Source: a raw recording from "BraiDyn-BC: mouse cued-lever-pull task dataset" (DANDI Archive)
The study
A collection of wide-field calcium imaging and behaviour from 25 mice over 15 training sessions. Water-restricted, head-fixed mice learn to pull a lever with the right forelimb within 1 s of a tone and hold it for water.

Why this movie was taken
It is one of many routine recordings, not chosen for its content; training day 1, awake female VGluT1-Cre::Ai162 mouse, 109 days old. GCaMP6s in excitatory neurons reports population calcium, not single cells. Dorsal cortex through intact skull; olfactory bulbs top, visual cortex bottom, left hemisphere left. Left panel: blue-excited fluorescence, fixed contrast. Right panel: blue minus violet dF/F against each pixel's 25th percentile in this clip, -3.6% (black) to +16.1% (white); some blood-flow signal remains on vessels. The 59.4 s excerpt has 199 frames, about 0.3 s each (9 raw frames averaged), so faster changes are blurred. Scale not recorded. Tones (0.2 s): 3.9, 24.8, 45.4 s (successful pulls); 34.1, 54.8 s (pull too short); 40.2 s (missed). Water: 4.3, 25.1, 45.8 s. Lever pulls and licks also occur between tones, including pulls near 9.6, 14.4 and 18.5 s.

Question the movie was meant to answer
How does activity across the dorsal cortex relate to tones, lever pulls, licking, water and body movement early in training?

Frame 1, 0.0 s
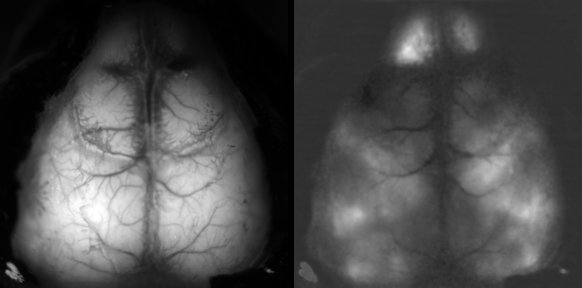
The dorsal cortex is already active about 4 s before the first tone, with calcium raised in some areas and low in others, so this is an awake animal between trials rather than a silent baseline. Excitatory VGluT1 neurons carry GCaMP6s, which brightens when spiking and synaptic input let calcium into the cells; each pixel pools many somata, dendrites and axons, and the sensor decays over hundreds of milliseconds or longer.

Both olfactory bulbs are strongly active, probably reflecting sniffing or odour input, though no breathing record is given. The left looks stronger, but the right bulb's resting fluorescence is only about half as bright, so the difference may be optical. Behind them, frontal cortex is near its low level, while patches of parietal and lateral cortex are raised in both hemispheres, probably including limb and whisker somatosensory areas, with further patches in posterolateral, visual-region cortex. The right medial patch outshines its left counterpart. Left-limb or trunk movement could do this, since somatosensory pathways cross, but the load sensor is nearly silent over these first 2 s, so any such movement was small or already over. Dark branching lines are surface vessels, where haemoglobin correction is incomplete.

The right forelimb pull should engage left motor and somatosensory cortex, while tone, licking and water can recruit auditory, orofacial and wider cortex. On day 1, the question is how far these responses stand out from spontaneous and movement-related activity.

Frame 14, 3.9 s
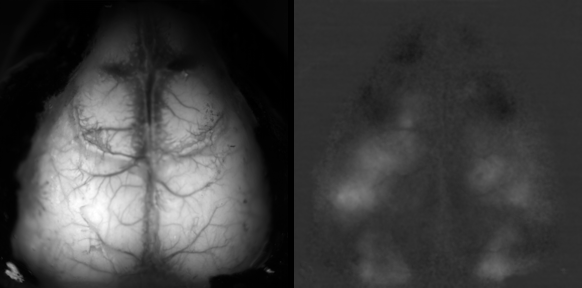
The cortex settles from its widespread active state, then builds a more local pattern before the tone could have driven it. Calcium falls across much of both hemispheres by about 1.2 s, and the olfactory bulbs fade to near or below baseline by about 2.7 s. The load sensor is almost silent throughout and no lick or pull is recorded, so this looks like the tail of a bout of arousal, sniffing or movement that ended before the clip, stretched by slow GCaMP6s decay.

From about 2.7 s, excitatory populations in the left posterolateral parietal cortex, probably whisker somatosensory, and in left medial frontal (motor) cortex become active. By 3.9 s the frontal focus has weakened, while activity joins the lateral patch to probable limb somatosensory cortex in an oblique band. Whisking or a slight right-limb adjustment could explain this left bias, but with so little body movement, spontaneous activity is as likely. The right parietal and posterior visual-region patches persist, weaker. Lateral frontal cortex dips on both sides, through reduced activity or residual blood-flow signal. Any tone response must therefore be judged against this ongoing activity.

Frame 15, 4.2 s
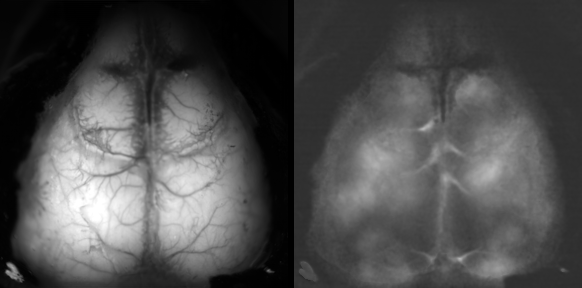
The cortex switches within about 0.3 s from local, left-biased activity to a broad bilateral state as the mouse responds to the tone. Lick contacts begin at 4.0 s, 0.1 s after the tone, and the pull and water both come at about 4.3 s, so this frame mixes tone, licking, pull and possibly reward onset. Excitatory populations brighten in probable limb somatosensory cortex of both hemispheres, and frontal cortex, low a moment ago, rises on both sides, its anterior part more on the right. The earlier left posterolateral focus no longer dominates, and the olfactory bulbs recover slightly.

A right-forelimb command alone should favour left sensorimotor cortex. The near-equal rise in the two hemispheres fits licking, which is already under way and uses both sides of the mouth, together with whole-body movement or arousal. Early in training, such movements are probably poorly restricted to the working limb.

The midline sinus and its tributary veins also change sharply, bright posteriorly and dark anteriorly; that is probably brain displacement or uncorrected blood signal during the movement, not neuronal calcium, and may inflate some of the diffuse rise. Licking and chewing are strong causes of brain displacement in other head-fixed mice [PMC12119086].

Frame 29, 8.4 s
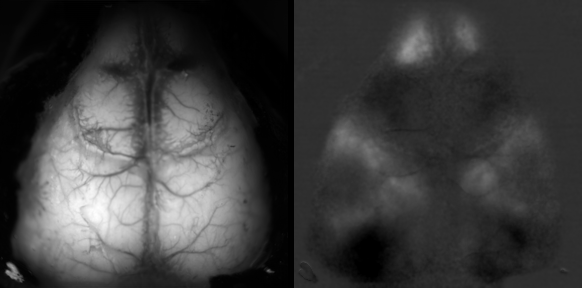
The broad response peaks at about 4.8 s, just after the water, then drains away unevenly between areas. At the peak, excitatory populations in right frontal and anterolateral cortex outshine their left counterparts. This is opposite to what a right-forelimb command alone predicts. Frontal cortex instead follows the mouth: it stays raised while lick contacts continue to 6.9 s, then falls to baseline by about 8 s, so licking, with frontal orofacial areas engaged, is the best match. The sinus and vein signal fades by 6.3 s while cortical patches persist, so it cannot account for all of the rise. It flashes again at 6.6 s as every active area brightens slightly, probably a further brief movement near the end of the lick and pull bout.

The olfactory bulbs follow a separate course: they climb steadily from 4.8 s, peak around 6.6–7.8 s and remain active after licking stops, probably as sniffing resumes or intensifies. Frontal cortex meanwhile falls below baseline by 8.4 s. Probable limb, trunk and orofacial somatosensory areas stay raised, perhaps from continuing movement feedback and slow sensor decay.

Visual-region cortex drops sharply from 7.8 s, most on the left. Reduced firing is likely, though delayed blood-volume absorption could deepen the dip.

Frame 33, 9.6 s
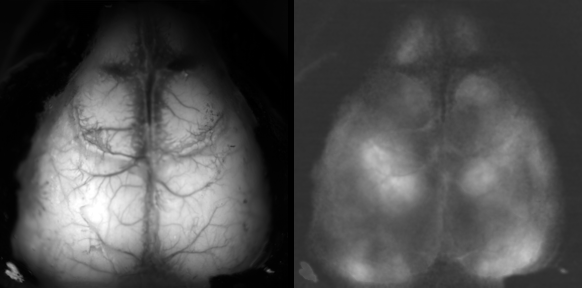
The cortex launches another broad active state without any tone, around a self-initiated lick and lever pull. Lick contacts start at 9.2 s and the pull at 9.6 s. Movement and arousal alone can therefore produce much of the pattern seen at 4.2 s, and that response cannot be credited to the tone.

The build-up is staged. By 9.0 s excitatory populations in probable left limb somatosensory cortex strengthen, medial to the earlier lateral focus, while frontal cortex stays low. The left limb area then doubles by 9.6 s. The left bias fits right-forelimb movement, and the early start suggests limb or postural adjustment before the registered lick and pull. Medial frontal cortex joins only from 9.3 s, as licking begins, and on both sides, so it is not a purely contralateral motor command.

Visual-region cortex rebounds from its dip, first posterolaterally on the right, probably through arousal or movement-related input. The olfactory bulbs fade from their earlier peak to a trough at 9.0 s. The sinus and veins flash at 9.3 s, with the first licks, and begin to fade by 9.6 s while cortical patches grow, again pointing to a brief movement-linked vascular or displacement signal.

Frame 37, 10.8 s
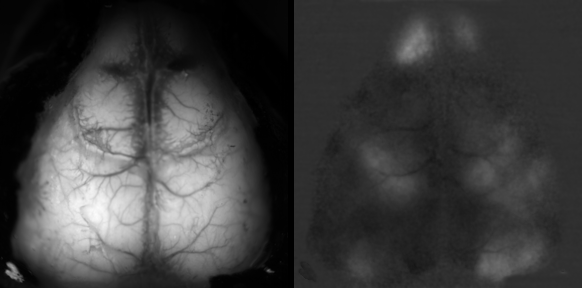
The movement-linked state collapses within about 1.2 s of the 9.6 s pull, as licking stops at 9.9 s and the lever is released at about 10.1 s, with no water to prolong either. Medial frontal cortex, the last area to join, is among the first to leave: it is weak by 10.2 s and near or below baseline by 10.5 s, about 0.6 s after the last lick. Probable limb and trunk somatosensory populations decline more slowly and still stand out at 10.8 s, through lingering sensory feedback, slow GCaMP6s decay from a higher peak, or both. The left bias seen around the pull has largely gone, leaving similar patches on the two sides.

Posterolateral visual-region cortex holds activity longer on the right than the left, so the fall is not a uniform loss of arousal. The olfactory bulbs go the opposite way, brightening by 9.9 s and staying high, again probably with sniffing.

Medial posterior cortex falls below baseline as cortical veins turn from bright to dark. Delayed blood-volume absorption may therefore exaggerate the apparent drop in firing.

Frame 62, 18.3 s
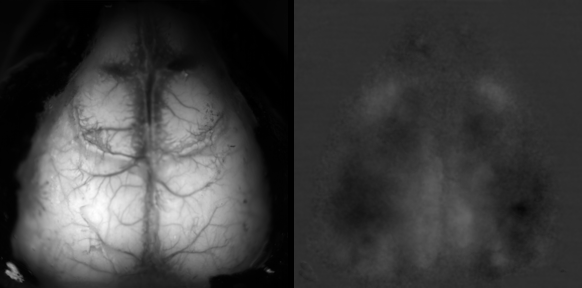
The cortex alternates between two opposed patterns while no tone or water arrives, with a self-initiated movement in between. Visual-region cortex flares on both sides from 11.4 s as the limb somatosensory populations and olfactory bulbs fade. From 12.6 s activity is prominent in paired strips beside the midline, probably retrosplenial cortex, and in frontal cortex, while limb areas lie below baseline. The load sensor is nearly silent, so this is a pause in movement.

The 14.4 s pull, with licks at 14.5–14.9 s, then drives the familiar broad state. By 14.7–15.0 s frontal, limb and orofacial populations rise on both sides with a vein flash, while visual-region cortex sinks below baseline. Frontal cortex is back at baseline by 15.6 s, as the bulbs brighten and a right limb patch outlasts the rest to 15.9 s, the same order as at 9.6 s. Delayed blood absorption may deepen the surrounding low.

Lateral somatosensory cortex remains depressed at 17.1 s. Visual-region cortex flares at 17.4 s, and at 17.7 s anterolateral frontal populations fire strongly on both sides, without any recorded lick or pull, vein flash or body load. This is spontaneous activity or an unrecorded face movement. It has mostly faded by 18.3 s, when medial posterior cortex is raised, so it does not build smoothly into the 18.5 s pull.

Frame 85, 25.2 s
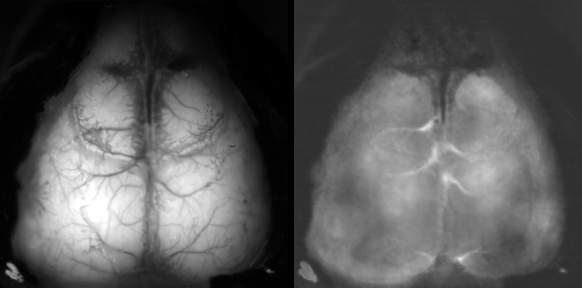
The cortex again pairs a tone, pull and water with a fast, broad bilateral activation, as in the first rewarded trial. The rise starts in the 24.9 s frame, when licking begins, just ahead of the pull at 25.0 s and the water at 25.1 s. By 25.2 s excitatory populations in probable limb somatosensory and frontal cortex have risen on both sides, the right frontal more, again not the left bias expected from a right-forelimb command alone. The bright sinus and veins mean that movement or blood signal inflates the diffuse rise. The olfactory bulbs stay low, so they do not share this fast activation.

The 18.5 s pull, with licks from 18.5 to 19.4 s, was followed by a comparable, weaker state from 18.6 s without a tone. Frontal cortex was at or below baseline in its anterolateral part by 20.7 s while somatosensory areas and the bulbs stayed high, repeating the earlier aftermath. At 21.6 s left visual-region cortex fell deeply while the right stayed active; by 24.0 s this asymmetry had reversed, which a uniform blood-volume change cannot explain. A brief visual flare at 24.3 s, strongest on the left, and modest bilateral frontal activity were already present before the tone.

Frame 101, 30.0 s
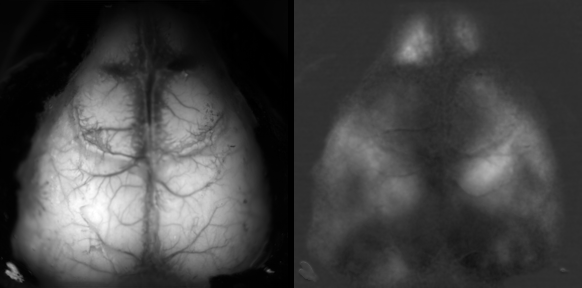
The rewarded response peaks within a second of the water, then outlasts the unrewarded episodes because the licking does: contacts run without a long break to 29.6 s. From 25.5 to 26.1 s excitatory populations are strongly active in anterolateral frontal cortex, again more on the right, and in limb and orofacial somatosensory areas, while medial frontal tissue near the midline is less active. Frontal activity then wanes but remains visible until 29.7 s, nearing baseline only at about 30.0–30.3 s, within 0.7 s of the last lick. After the 9.6 and 18.5 s pulls it also left about 0.6–0.7 s after the last lick, so the length of the lick bout is the main difference.

The right limb or trunk somatosensory patch holds high until 29.1 s and still outshines its left partner at 30.0 s. Slow GCaMP6s decay alone is unlikely to sustain this, so left-body or postural feedback probably contributes. Veins re-brighten at 28.2–28.8 s, and body load is highest so far in this part of the clip, consistent with another movement.

The olfactory bulbs climb from 25.5 s, stand out by 27 s and stay bright, left more than right, repeating the delayed, probably sniff-related phase while licking continues. Visual-region cortex sinks, sparing a left posterior patch.

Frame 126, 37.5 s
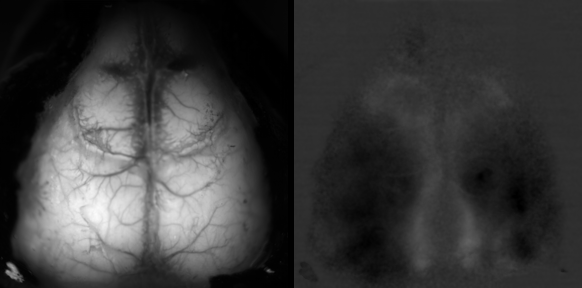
The cortex responds to the failed trial with a broad activation that ends sooner than in rewarded trials, and the lick bout is also shorter, 34.3–34.9 s. A smaller bilateral rise had accompanied a brief lick bout at 30.6–30.9 s with no tone or pull. Activity was already structured before the 34.1 s tone: by 33.6 s medial frontal cortex on both sides and left posterolateral, probably whisker, cortex were raised, while the olfactory bulbs were low.

The rise begins at 34.5 s, with a bright sinus and vein flash that inflates its start. By 35.1 s, around the too-short pull, the vein flash has gone, yet frontal, limb somatosensory and posterolateral visual-region populations remain active bilaterally and the right limb patch has grown to the strongest, which supports a neuronal source. Frontal cortex falls below baseline by 36.0–36.3 s, while somatosensory areas stay active and the bulbs peak at 35.7 s, 0.8 s after the last lick.

By 37.5 s bulb activity is gone and somatosensory cortex deeply depressed, leaving paired retrosplenial strips, as at 13.2 s; body load is low, so the mouse has largely stopped moving. The former right limb peak now holds a focal low, perhaps reduced firing plus delayed blood absorption. Weaker strips coexisted with somatosensory activity at 33.6 s, so the opposition is not strict.

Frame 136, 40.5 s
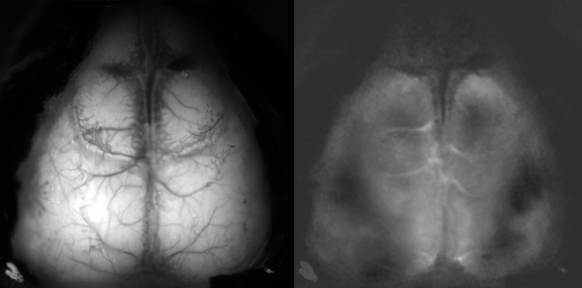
The cortex answers the missed tone with a broad bilateral rise before any pull. In the frame starting 0.3 s after tone onset, frontal, medial parietal and retrosplenial populations have risen together, while the olfactory bulbs stay low and lateral foci remain depressed. The early rise in rewarded trials therefore needs neither water nor a timely pull. Lick contacts begin at 40.4 s, so the mouse has responded to the tone with its mouth rather than its limb. Licking is the likeliest driver, though sound-evoked arousal could add. The bright veins fit this movement and warn that displacement or blood signal adds to the rise.

Beforehand, cortex passes through brief, opposed states with no lick or pull recorded, probably spontaneous. Anterolateral frontal cortex activates on both sides at 37.8–38.1 s and fades by 38.4 s. Visual-region populations then flare bilaterally at 38.7–39.0 s, but fall far below baseline by 39.6–39.9 s, leaving retrosplenial strips. Synchronous firing followed by a shared pause is one explanation, with delayed blood absorption deepening the fall. Spontaneous 5-Hz bouts shared by visual and retrosplenial cortex occur in other awake mice [PMC12894671], but are too fast to be tested at this frame rate. This state did not stop the mouse from detecting the tone, since it licked within about 0.2 s.

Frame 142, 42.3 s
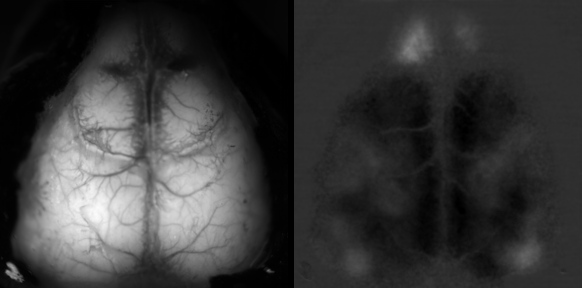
The missed tone's broad rise becomes the usual movement sequence without water or a counted pull. The mouse licks at 40.4–40.9 s and pulls only at 41.2 s, too late to count, so sound alone is a weaker explanation. Frontal and limb somatosensory populations strengthen at 40.8 s as the retrosplenial strips fade. By 41.1 s probable limb and trunk areas dominate on both sides, brighter on the right, and they keep most of that strength to 41.4 s after the vein flash is gone, which supports a neuronal source. Frontal cortex is already waning by then and near or below baseline by 41.7 s, 0.8 s after the last lick, the usual order.

The olfactory bulbs join at 41.1 s, about 0.9 s after the tone. That delay matches the first two rewarded trials, but here they peak by 41.7 s, soon after the brief licking ends, instead of climbing for seconds. Visual-region cortex flares at 41.4 s, most broadly on the left.

By 42.3 s most of the cortex is depressed, leaving paired posterolateral foci and fading bulbs. So steep a fall, given slow GCaMP6s, suggests delayed blood absorption adds to reduced firing. Without water, licking stops early and nothing prolongs the response, as in the failed trial.

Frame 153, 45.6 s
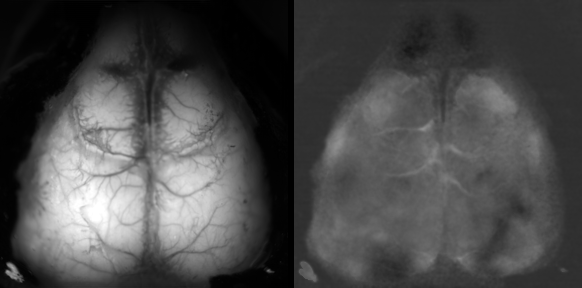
The cortex answers the 45.4 s tone with another broad bilateral rise, from the same kind of pre-tone state that preceded the missed trial. By 42.9 s the olfactory bulbs have faded and posterolateral cortex is deeply depressed. Anterolateral frontal populations then recover weakly on both sides at 43.2–43.8 s, more on the right, visual-region cortex flares to a peak at 44.1 s and spreads medially by 44.4 s, and by 45.0 s mainly retrosplenial strips remain. Because this sequence precedes a successful pull here and a miss earlier, it does not decide the outcome.

At 45.6 s, as licking and the pull begin at 45.7 s and the water arrives at 45.8 s, lateral, probably orofacial, cortex and anterolateral frontal cortex lead on both sides, the frontal part again brighter on the right. Small anterolateral and lateral foci were already visible at 45.3 s, in the frame containing the tone but before the first lick contact, and the left lateral one at 44.7–45.0 s. Mouth or face movement, or its preparation, may therefore have preceded the tone. Limb somatosensory cortex does not yet stand out, and the bulbs stay low. Bright veins again suggest that movement or blood signal inflates the diffuse rise.

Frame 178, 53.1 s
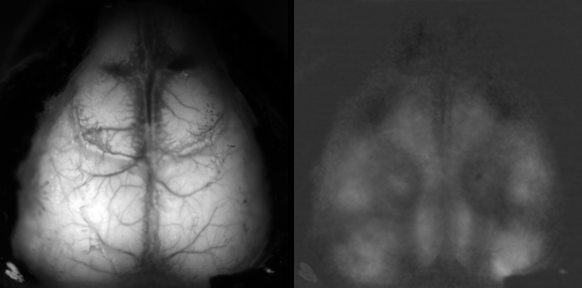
The cortex again sustains its rewarded response for several seconds, then flips into the medial, between-movement pattern. Excitatory populations in right anterolateral frontal cortex peak at 46.2 s, 0.4 s after water, with limb and orofacial somatosensory areas active on both sides. A second wave follows at 48.6–48.9 s, when veins flash again and left limb cortex reaches its own peak, above the right; body load over 48–50 s is the highest of the clip, so vigorous movement probably drives it. Frontal activity lasts to about 50.1 s and is near baseline by 50.7 s, 1 s after the last lick at 49.7 s. This closely matches the second rewarded trial and strengthens the case that licking and consumption prolong it. Somatosensory activity outlasts it, then mostly subsides by 51.9 s.

The left olfactory bulb is already rising at 46.8 s and both are bright by 48.0 s, while licking and frontal activity continue, so licking does not prevent the bulb response.

By 53.1 s the bulbs are low, and retrosplenial, medial frontal and visual-region populations are active bilaterally around weaker limb areas. A left posterolateral patch, probably whisker cortex, was a local low during the reward response and is now active, so neighbouring somatosensory territories switch separately, perhaps as consumption ends and whisking or quiet attention resumes.

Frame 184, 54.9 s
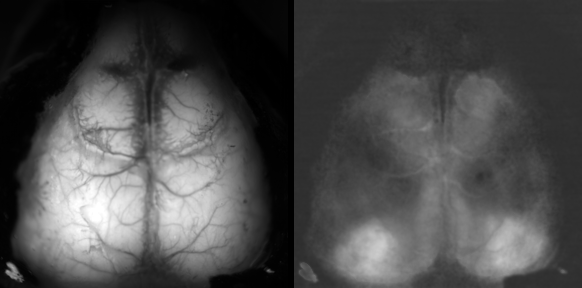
The cortex enters this trial from a visually dominated, between-movement state, then begins the familiar broad rise around the 54.8 s tone. By 53.7 s, excitatory populations in visual-region cortex strengthen on both sides alongside retrosplenial and medial frontal cortex. Both limb areas sink, with the deepest focal low on the right, where earlier responses peaked; reduced firing plus delayed blood absorption could explain this. Lateral somatosensory and frontal activity then ebbs to a trough at 54.3 s, while visual cortex stays raised.

Medial frontal populations re-activate bilaterally by 54.6 s, essentially before the tone, so this step may be movement preparation or spontaneous. By 54.9 s frontal cortex is broadly active, its anterior part stronger on the right, visual cortex brightens again and limb areas begin to recover. The bulbs stay low. Brightened veins suggest that movement or blood signal adds to the rise. Because visual cortex is high here but was low before the previous two tones, the frontal rise does not require one fixed pre-tone state.

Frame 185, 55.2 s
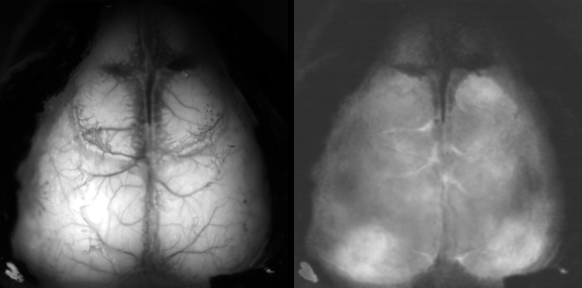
The cortex turns the frontal-led rise into a broad bilateral activation within about 0.3 s, starting 0.4 s after the tone. Licking has begun at 55.0 s, but the lever does not move until 55.6 s, so this rise goes with the tone and licking and comes before the too-short pull. Excitatory populations in limb somatosensory cortex gain the most: the focal low on the right has filled in and the left limb area now matches the retrosplenial strip beside it. A uniform movement or blood offset could not erase that local contrast, so region-specific firing is likely, although the brighter veins suggest that such signal inflates the overall rise. Limb preparation or postural adjustment could recruit these areas before the pull.

Right anterolateral frontal cortex is again the frontal peak, as in the rewarded trials, so this bias needs neither water nor the pull itself; orofacial or left-body movement could contribute, as could a fixed difference between the hemispheres. Visual-region cortex was already high and changes little, which suggests its activity carries over from the earlier state. Lateral parietal pockets on both sides, possibly whisker-related, stay lower than their surroundings. The olfactory bulbs rise only faintly, consistent with their later, probably sniff-related phase.

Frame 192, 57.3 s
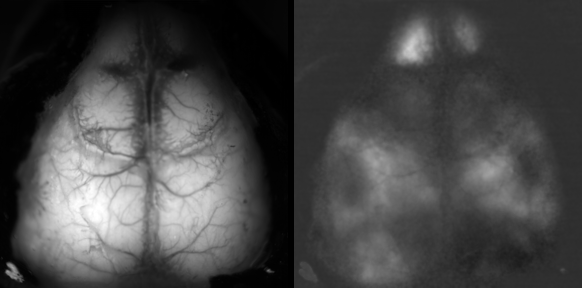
The cortex runs the failed trial through its usual movement sequence, handing activity from visual and frontal areas to somatosensory cortex and then the olfactory bulbs. Visual-region populations drop sharply by 55.5 s, just as limb areas strengthen, so the two move in opposite directions and a uniform blood or displacement signal cannot explain it. Frontal activity peaks near 55.8 s, right-biased again, with strong limb patches on both sides; these stay strong at 56.7 s after the vein signal has faded, supporting a neuronal source.

Frontal cortex approaches baseline by 57.3 s, about 2.5 s after the tone. That is roughly 1 s longer than in the earlier failed trial, and the licking is longer too, 1.3 s against 0.6 s; in both, frontal activity ends about 1 s after the last lick. Bout length therefore matters even without water. Somatosensory activity outlasts it, probably through movement feedback and slow GCaMP6s decay.

The bulbs climb most steeply from 56.7 s, left more strongly, as licking ends at 56.3 s. The lateral parietal pockets stay lower than their surroundings throughout. If they are whisker cortex, this fits other mice, in which arousal hyperpolarises barrel cortex [PMC5883328], and bulb activity need not accompany strong whisking. Right visual-region cortex ends below baseline, perhaps deepened by delayed blood absorption.

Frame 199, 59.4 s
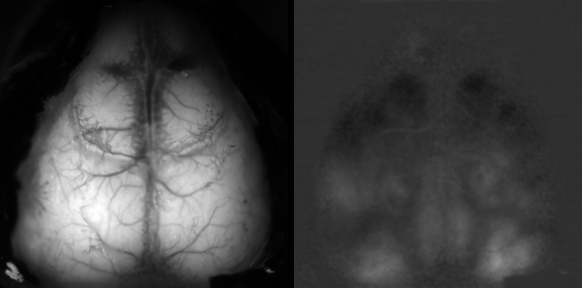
The cortex ends the failed trial by swapping its movement-related pattern for the medial and visual one, as at 37.5 and 53.1 s. Somatosensory populations collapse by 58.2 s, leaving a small right limb focus and a left anterolateral, probably orofacial, remnant. The olfactory bulbs fade more slowly and are nearly gone by 59.4 s.

Visual-region cortex falls below baseline on both sides by 58.2 s, then rebounds by 58.8 s with the retrosplenial strips, while frontal cortex sinks deeply. Opposite changes this fast argue against a shared blood signal and suggest networks re-engaging as movement stops. The strips weaken after 59.1 s, as frontal cortex partly recovers.

The left posterolateral, probably whisker, patch turns from a local low to weakly active, as after the third reward, so this switch does not require water to have been consumed. The right limb focus shows a small dim spot inside a brighter ring. The same spot was visible there at 3.9, 8.4 and 33.9 s, and is where the focal low is deepest at 37.5 and 54.3 s, so it is probably a fixed local feature, such as a vessel or blood absorption, rather than a new drop in firing.

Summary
Excitatory neurons of the dorsal cortex alternate between a movement-linked state and a medial-visual state, reported by pooled GCaMP6s calcium. Around every tone and every recorded lick bout, frontal and limb somatosensory populations rise on both sides, within about 0.3–0.6 s of a tone. Frontal activity then falls first, somatosensory activity outlasts it, probably through movement feedback and slow sensor decay, and the olfactory bulbs brighten late. This sequence followed the rewarded tones (3.9, 24.8, 45.4 s), both short pulls (34.1, 54.8 s), the missed tone (40.2 s) and the untoned pulls at 9.6, 14.4 and 18.5 s. Frontal activity lasted about 3–5 s after water in the rewarded trials and about 1–2.5 s in the others, and in every case came back to baseline 0.6–1.0 s after the last lick. Between bouts, retrosplenial strips, often with visual-region cortex, stood out while limb areas sank (13.2, 37.5, 54.3 s); at 59.4 s frontal cortex was low as well.

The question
Partly. Activity relates most consistently to licking. Lick contacts begin 0.1–0.3 s after each tone, usually before the pull, and right anterolateral frontal calcium follows the lick record closely (correlation 0.85 at a 0.3 s delay). The 9.6 and 14.4 s pulls show the pattern without a tone, the missed tone shows it starting 0.7 s before any pull and without water, and a brief lick bout at 30.6–30.9 s gives a weaker version with neither tone nor pull. So neither tone, counted pull nor reward is required. Water probably prolongs frontal activity by prolonging licking. Pull, licking and body load overlap heavily, and in other mice neurons in the mouth field of anterolateral motor cortex respond in both licking and forelimb pulls [PMC10255067], so their contributions cannot be fully separated. Vein flashes accompany lick onset and contaminate the early rise. One session cannot show learning.

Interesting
Right frontal and medial limb peaks often exceed the left although the right forelimb pulls (4.8, 25.8, 46.2, 55.8 s), while the more lateral limb area is stronger on the left at 9.6, 48.6 and 56.4 s. In a resting recording from this mouse the day before, almost without pulls, right frontal signal already varies about twice as strongly as left. The frontal bias therefore probably reflects a standing hemispheric or optical difference more than the task. Switching the working limb would test this.

The olfactory bulbs follow licking by about 1.5 s and, after short bouts, peak 0.3–1.0 s after the last lick. Delayed sniffing is plausible but no breathing was recorded. The left bulb's larger signal is probably optical: the right bulb is only half as bright at rest, and a second mouse shows the same difference. Record nasal airflow.

Anterolateral frontal cortex flares on both sides at 17.7 s, and more weakly at 37.8 s, with no lick, pull or vein flash and little body load. Strong frontal activity therefore does not always mean licking; face video could reveal whisking or jaw movement.

Limb areas, especially the right, develop focal lows after strong activity (37.5, 54.3 s). This could mean local suppression as networks switch, or delayed blood absorption. The right low is deepest at one fixed spot, which also shows as a dim centre inside the active patch at 3.9, 8.4 and 59.4 s, so absorption probably contributes. Record spikes there alongside haemoglobin imaging, or repeat in GFP control mice.

